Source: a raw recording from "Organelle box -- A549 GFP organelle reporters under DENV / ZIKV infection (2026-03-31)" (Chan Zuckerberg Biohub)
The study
Live A549 human lung adenocarcinoma cells, each well carrying one GFP-tagged organelle marker, were imaged by spinning-disk confocal every 6 h with dengue virus, with Zika virus, or uninfected. The collection allows organelles to be compared across these conditions. With this marker there are 9 dengue, 9 Zika and 17 uninfected fields; fields of one well may overlap and are not independent replicates.

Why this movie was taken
It is one field of dengue well C6, not chosen for what it shows. Left: GFP-RAB11A, a marker for recycling endosomes, as a maximum projection that may not span the full cell depth (gamma 0.7, fixed contrast; the brightest parts can saturate). Right: label-free phase, one plane, reconstructed from brightfield. There are only 4 frames, at 0, 6, 12 and 18 h after the first; filming began a few hours after virus was added, dose not given. Scale 0.352 µm per pixel. No channel reports which cells are infected. Bleaching, drift and focus are uncorrected, and cells can move, divide or detach unseen between frames.

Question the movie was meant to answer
In a dengue-exposed well, do the RAB11A signal, cell shape or cell cover change over 18 h, and if so how?

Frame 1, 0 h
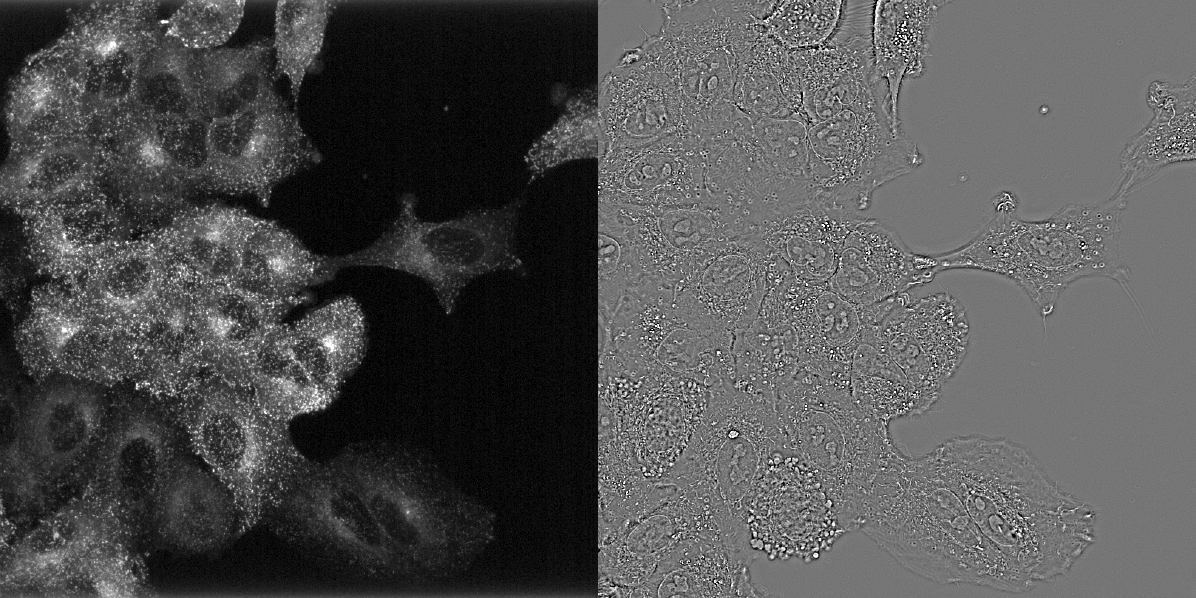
These A549 cells are lung epithelial cells that continually internalise membrane and receptors and return much of that cargo to the surface. RAB11A, a small GTPase, in its GTP-bound form sits on recycling endosomes and recruits effectors and motors that carry them between a hub near the centrosome and the cell periphery. Dengue virus enters by endocytosis and replicates on ER membranes, and other work has implicated RAB11 in flavivirus trafficking and release, so the test is whether this compartment, or the cells themselves, change over 18 h.

At this point the recycling system looks conventionally organised. Many cells hold a compact RAB11A cluster beside a dark nucleus, with fine puncta reaching the margins, consistent with a hub feeding peripheral carriers. GFP level differs greatly between neighbours, probably through expression and cell thickness, so brightness cannot identify infection. Most cells form a cohesive island bordering open substrate; one polarised cell remains tethered to it by a drawn-out process, and a thinly spread pair of nuclei lies at the lower edge. In phase, two cells are packed with coarse granules, the lower one compact and only diffusely RAB11A-positive; they may be stressed or dying, but nothing ties that to virus. This is already hours after exposure, not a pre-infection baseline.

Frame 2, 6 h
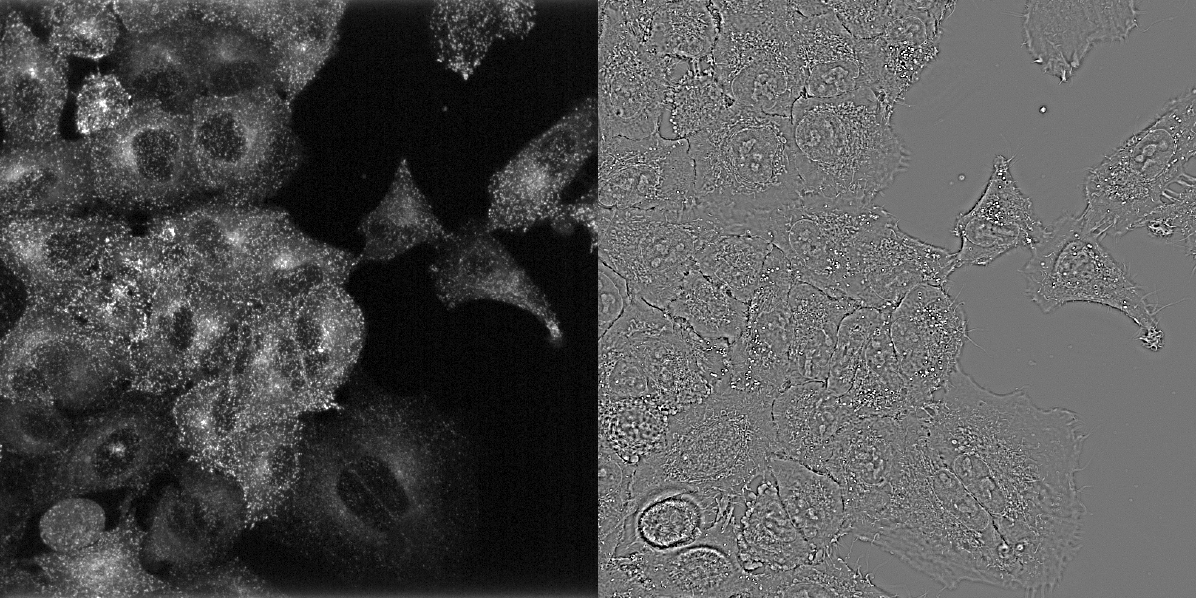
The island stays cohesive, and its cells keep spreading and rearranging while others enter across the gap. The thin pair of cells at its lower edge has widened into open substrate and closed the notch beside it. A dark seam between their nuclei suggests two apposed cells, and their fainter RAB11A probably reflects thinning. Where one tethered cell stood, two smaller cells now touch; division is likely, though a neighbour may have migrated in. One of them trails a tail whose tip is rich in RAB11A but also raised and tangled in phase, so thickness may add to the signal.

Recycling endosomes change unevenly. Two upper cells, probably the same as before, now have a looser RAB11A crescent around the nucleus in place of a compact hub, while cells in the middle of the island keep theirs. Coarser RAB11A clumps appear deeper in the island, perhaps through endosome clustering or cell overlap. A compact cell at the upper left, partly parted from its neighbours, is especially RAB11A-bright, which its rounding could explain. This patchiness could reflect cell shape, cell cycle or infection.

The compact granular cell has probably survived: a flatter cell in its place keeps the bead-like fringe and faint, diffuse RAB11A, now pressed against a neighbour. The second granular cell also remains. A smooth, rounded cell nearby, with finely punctate RAB11A over a diffuse background, could be mitotic or dying. Widespread cell loss is not evident.

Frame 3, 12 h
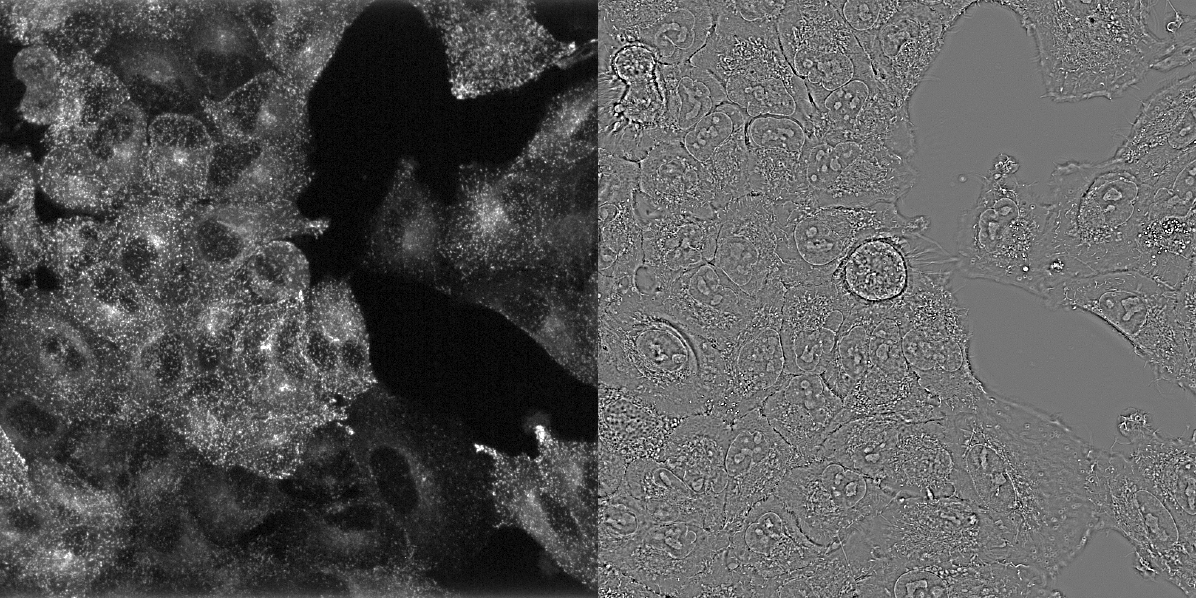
The open substrate is closing as cells on the far side spread and join; cells now cover about 85% of the field, against about 70 to 75% at 6 h. The two tethered cells and their neighbours now form a nearly continuous sheet, their apex almost meeting the island across fine processes, and two RAB11A-bright cells have entered at the lower right. Their narrow tips are rich in RAB11A. One lies beside a raised, tangled knot typical of a retracting tail, where thickness would brighten it. The other, and a RAB11A-rich corner of the cell advancing from the upper right, lie on flat margins, so recycling membrane may really collect there.

The upper island is now packed with smaller cells, consistent with division or inward migration. Some show compact hubs where the looser crescents were, so that loosening need not be lasting, though individual identities are lost. The thin pair's seam is no longer visible, and one elongated nucleus now dominates there.

A rounded cell at the island edge keeps punctate RAB11A around a dark centre. It has lost a clear nuclear outline and fine fibres radiate beside it, so it is probably in mitosis. A lobed one at the upper left, with diffuse RAB11A, could be dividing or dying. The bead-fringed lower cell is gone, with smooth flat cells in its place, while the granular cell at the left persists. Cover has increased, so these cells show no clear dengue-driven collapse.

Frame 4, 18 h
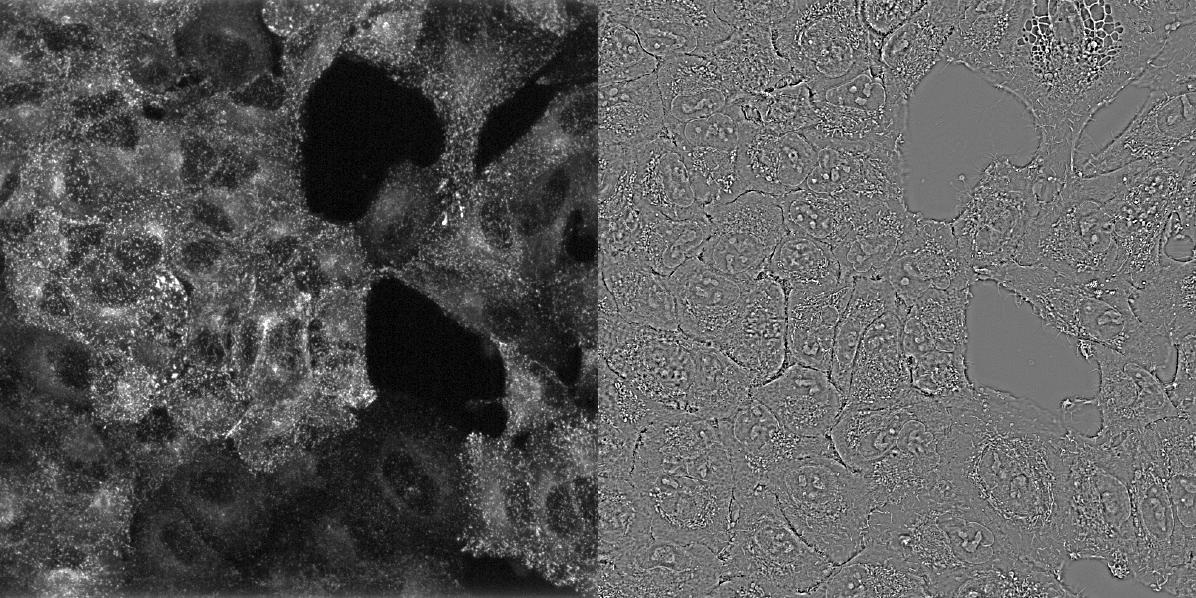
The A549 cells have almost finished joining into one sheet, covering just over 90% of the field. A cell at the upper right, probably the one whose RAB11A-rich corner faced the gap, has sent a broad arm down to the far-side cells, and the small RAB11A-dim cell now meets the island, splitting the open channel into enclosed pockets. Adhesion at these bridges probably lets cells close the gaps from several sides. Coarse, elongated RAB11A clumps lie where the arm meets its neighbours. Recycling membrane may be delivered or held up there; phase shows no thick knot under them, though overlapping margins could still look similar. Larger clumps, about 1 to 3 µm across, also fill one side of a cell within the island beside a widened cleft, so coarse endosomes are not confined to new bridges.

Both the rounded and lobed cells are gone, with flat cells in their places. Division and respreading would fit, particularly for the rounded cell, but loss and replacement cannot be excluded.

RAB11A remains punctate, though compact hubs stand out less in the upper island. The arm-bearing cell has perinuclear vacuoles up to about 5 µm wide without clear RAB11A rims, suggesting another compartment. At 12 h the visible part of the cell here was granular without this honeycomb, but its nucleus was mostly out of view and its identity is uncertain, so onset cannot be timed. Zika virus vacuolates some cells (PMC7508361), but other stress can too. Overall, cover rises over 18 h, with no uniform RAB11A change attributable to dengue.

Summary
RAB11A-positive recycling endosomes return internalised membrane and receptors to the surface, often by way of a hub near the centrosome. In these A549 cells the compartment stays punctate throughout, while the epithelium spreads from about 64% to just over 90% cover. At 0 h a cohesive island borders open substrate, and many cells hold a compact juxtanuclear cluster with finer peripheral puncta. By 6 h the thin lower cells have spread, two cells stand where one tethered cell was, and two upper cells show RAB11A as a looser perinuclear crescent. A bead-fringed granular cell probably persists to 6 h, and another to 12 h. By 12 h cells across the gap have joined, smaller cells pack the upper island, and some compact hubs are again visible there. By 18 h cell bridges divide the remaining substrate into pockets, hubs stand out less, and coarse RAB11A clumps lie near one bridge and inside the island. Migration, spreading and probably division raise cover. Rounded cells appear and are later gone, but their fates fall between frames.

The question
Partly. Cell cover clearly rises and cells change shape as they spread, bridge gaps and pack together. Three uninfected fields fill in just as much (to 89 to 96%), so this closure is ordinary A549 growth and spreading. RAB11A changes locally: looser crescents at 6 h, bright narrow tips at 6 and 12 h, coarse clumps at 6 and 18 h. Its median level inside covered areas changes by only about 5%, without bleaching correction. The sharpest perinuclear hubs lose about 12% of their contrast by 18 h, and 8 to 11% in two other dengue fields, against a change of -3 to +6% in the uninfected fields. That is a lead, not an effect: it is smaller at finer scales, the dengue fields share one well, and packing or cell cycle could cause it. Neither widespread cell loss nor collapse is seen, though replaced deaths could be missed. No change can be attributed to dengue, because infected cells are unmarked and there is no pre-exposure frame.

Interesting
1. At 18 h one bridging cell has a honeycomb of perinuclear vacuoles up to about 5 µm wide without clear RAB11A rims. No such honeycomb was seen in three uninfected or two other dengue fields, which had only smaller or isolated vacuoles, but one cell proves nothing. They could be swollen late endosomes, macropinosomes or dilated ER, from infection or other stress. The vacuoles are clear; their identity, onset and cause are unknown. Test with LAMP1, ER and dengue NS3 or E staining, comparing frequency in uninfected wells.

2. RAB11A is concentrated in narrow tips at 6 and 12 h and as coarse clumps beside a new bridge at 18 h. Recycling may supply adhesion proteins there. Confidence is low: some tips end in thick knots, bright tips also occur in uninfected cells, and similar clumps lie inside the island. Test with z-stacks, a membrane marker, E-cadherin and RAB11A knockdown, imaging every few minutes.

3. RAB11A hubs differ between neighbours, loosen in two probably persistent cells at 6 h, and fade slightly across three dengue fields by 18 h. Centrosome position, cell cycle, packing or infection could drive this. Confidence is moderate for the difference, low for the cause. Test with centrosome and cell-cycle reporters in tracked cells, replicate wells, then viral staining.

